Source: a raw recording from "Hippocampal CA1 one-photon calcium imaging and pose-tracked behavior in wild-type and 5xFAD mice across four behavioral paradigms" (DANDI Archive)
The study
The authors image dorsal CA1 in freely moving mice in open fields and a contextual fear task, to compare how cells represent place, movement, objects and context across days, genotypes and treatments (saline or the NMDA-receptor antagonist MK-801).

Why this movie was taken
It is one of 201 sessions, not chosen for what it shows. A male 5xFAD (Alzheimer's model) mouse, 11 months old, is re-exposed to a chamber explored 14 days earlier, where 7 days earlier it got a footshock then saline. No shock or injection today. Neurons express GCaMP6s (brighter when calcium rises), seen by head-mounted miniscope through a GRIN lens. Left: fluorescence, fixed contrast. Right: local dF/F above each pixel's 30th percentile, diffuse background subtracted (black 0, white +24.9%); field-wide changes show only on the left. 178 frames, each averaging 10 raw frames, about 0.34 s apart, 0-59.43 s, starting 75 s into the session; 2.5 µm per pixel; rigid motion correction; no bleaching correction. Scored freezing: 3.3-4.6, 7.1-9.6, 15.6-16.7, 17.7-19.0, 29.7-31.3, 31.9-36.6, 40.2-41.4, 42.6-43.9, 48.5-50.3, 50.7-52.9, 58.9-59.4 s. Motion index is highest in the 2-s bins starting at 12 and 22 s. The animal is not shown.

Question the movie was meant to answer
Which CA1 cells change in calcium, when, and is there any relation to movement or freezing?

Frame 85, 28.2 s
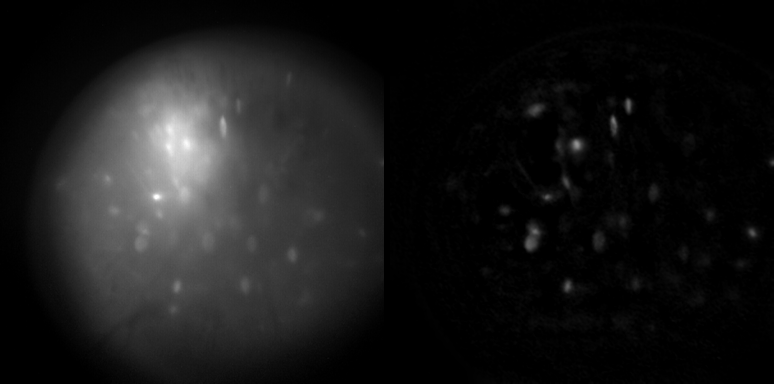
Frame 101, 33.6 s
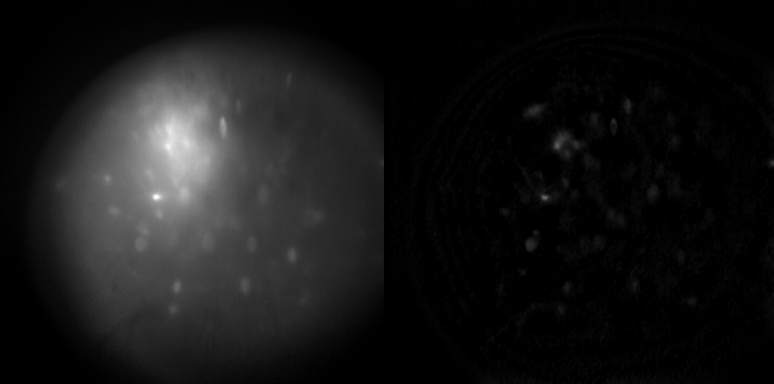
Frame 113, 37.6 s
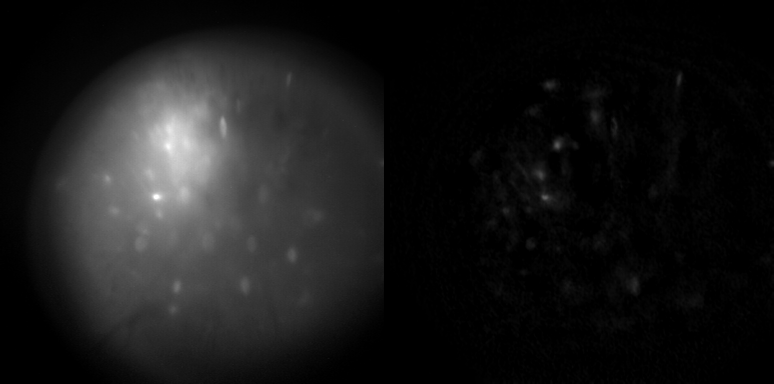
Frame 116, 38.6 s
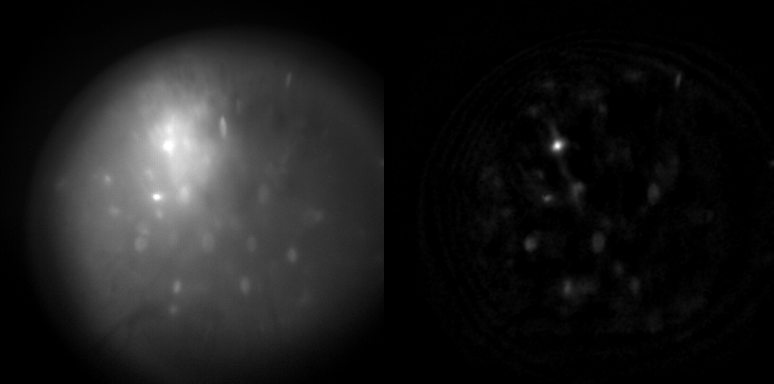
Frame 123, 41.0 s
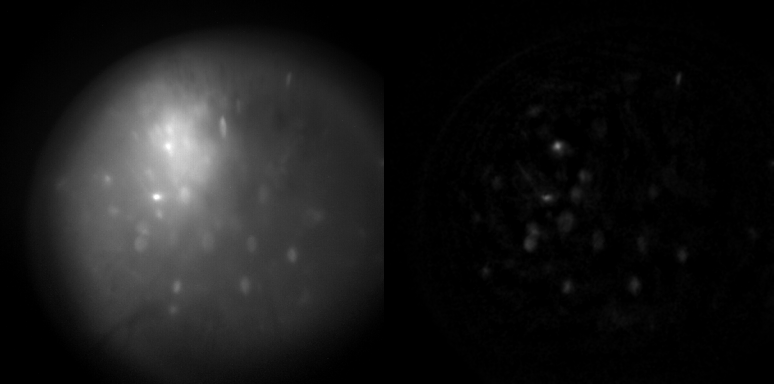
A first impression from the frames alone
A process lights up 1-2 s before its probable parent soma bursts. Seen: at 27.9-28.5 s a thin tapered segment, with a faint thread toward the later-bursting soma, appears while that soma is only a remnant. The soma rises slightly at 29.2 s and jumps at 29.9 s; the segment is still faintly visible at 30.6 s. At 38.6-38.9 s the same soma bursts and its long process seems to follow nearly the same course. The notes treated these as separate items. Established: CA1 dendrites can generate local calcium spikes and plateau potentials, and these can precede or promote somatic bursting. Inference: the 27.9 s segment may be a dendritic event ahead of the soma, the reverse of the soma-to-dendrite order in the other bursts. Ownership is uncertain, and the compact cell and an elongated sparse-side cell brighten at 27.9 s too, so a small focus change is a serious rival.

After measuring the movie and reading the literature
Probably two overlapping neurons, not dendrite before soma
A small elongated spot lights up about two seconds before a nearby brain cell, but its only other clear flash came while that cell was silent and it did not respond to any of the cell's six rises, so it is probably part of a different, overlapping cell.

The tests that would decide this could not be run: tracing ownership by two-photon imaging, full-rate traces and the rest of the session. The clip is one minute of about five, with ten raw frames averaged per frame. What follows concerns one segment and one soma in one mouse.

The sequence is real. An elongated segment, 29 by 13 µm, goes from nothing to its peak in two frames at 27.9 s, while the nearby CA1 soma is falling; the soma jumps only at 29.9-30.2 s. The step is over ten times the site's robust noise. It is not a focus step: shift stays within 0.2 px, frame correlation holds through the onset, and only 3 of 77 bright spots rise by more than 2%. Averaging could blur the lag by about 0.3 s but cannot create two seconds. Projection is another matter: a one-photon image sums depths, so two cells can look like one, and this could have produced the finding.

The proposed ownership is not supported. Of the segment's two clear transients, one (57.8 s) comes while the soma is silent, with a matching footprint (correlation 0.79) and before the motion disturbance at 58.8 s; it is the only one of 77 spots to rise by more than 2% at that frame. At none of the soma's six onsets does the segment respond above 2 SD. The signals are almost uncorrelated. The order is not above chance: one of six soma onsets (P=0.33), and 22 of 38 neighbouring pairs over four movies (p=0.42). These order tests have little power.

Several results go the other way. The soma's upper process responds clearly in just one of six onsets, so absence of back-propagation is well tested only at 38.3 s. The courses coincide for a short stretch. A faint thread at 27.9 s ranks at the 98th percentile of random placements, as it does in the true burst, and its unmixed signal correlates with both segment and soma. Unmixing gives small segment rises at 9.1 and 38.6 s that the unclipped signal does not show.

I favour two overlapping neurons, about 80%. That is an inference; dissociation is what is seen, and cause is untested. Overlap is described as intrinsic to microendoscopic data (PMC5871355) and as a source of false local dendritic signals (PMC6974354). Dendrite-first events are known from two-photon work in CA3 (PMC13475495), so little would be new either way. The record, as far as I could read it, does not report this, and I found no source paper. The archive's own footprints for this session are the cheapest next check.

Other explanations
1) Local dendritic event of the same neuron, ahead of its burst: about 10%. For: order and adjacency, shared stretch, weak thread. Against: 57.8 s without soma, and no segment signal at 38.3 s when other processes light. A strongly decoupled dendrite could still do both, so it is not excluded.
2) Focus or motion: about 3% for the segment, more plausible for the faint threads. Against at 27.9 s: shift at most 0.2 px, frame correlation about 0.988 in frames 83-84 (it dips to 0.981 at frame 86, after the peak); 3 of 77 bright spots rise by more than 2%, one saturated. Against at 57.8 s: there is a real disturbance at 58.8 s (0.963), but the segment rises at frames 172-173, with correlation 0.988 and steady shift, and is 1 of 77 spots to rise by more than 2%. For: fine-detail index rises 4-8% at 27.9-28.2 s as the field dims, and the compact cell and its thread also rise.
3) Crosstalk from the bright neighbours: about 2%; at 27.9 s (186,144), and at 57.8 s (192,146), were both falling as the segment rose.
4) Two cells linked by common input: about 5%; untestable with one pair.

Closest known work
Nearest for the favoured explanation: PMC5871355 (passages read), CNMF-E: strong spatial overlap of neurons is intrinsic to microendoscopic data and must be unmixed. Same kind of situation; it does not treat this cell pair. Nothing is left as new beyond one more example.
PMC6974354 (passages read), layer 5 V1: branch-specific events are rare; overlapping dendrites of other neurons and motion can give false local dendritic signals. Same warning; different area, two-photon.
Nearest for the dendrite-first reading: PMC13475495 (passages read), CA3 two-photon: dendritically initiated Ca2+ spikes were often followed by more somatic activity. Differs: ownership traced, other area. Its introduction says localized signals in perisomatic CA1 dendrites are relatively rare.
PMC12483510, PMC10153397: seen in search only, not opened.

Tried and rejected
Left-panel spot contrast for the soma is unusable because soma and neighbours saturate. A first unmixing failed and a repeat returned nothing. Extra unmixed segment rises at 5.7, 14.8, 20.1, 24.2 and 32.9 s may be leakage; counting them gives 2 of 6 soma onsets preceded, P=0.42. The decay fit was ill-conditioned (27 s and 1.4 s), so no time constant is quoted. My first draft said the segment 'should follow' soma bursts; the added control shows that this is well tested in just one burst, so I lowered the probability. Freezing was not analysed: two events cannot test it. Full-rate and whole-session traces, and two-photon tracing, could not be run.

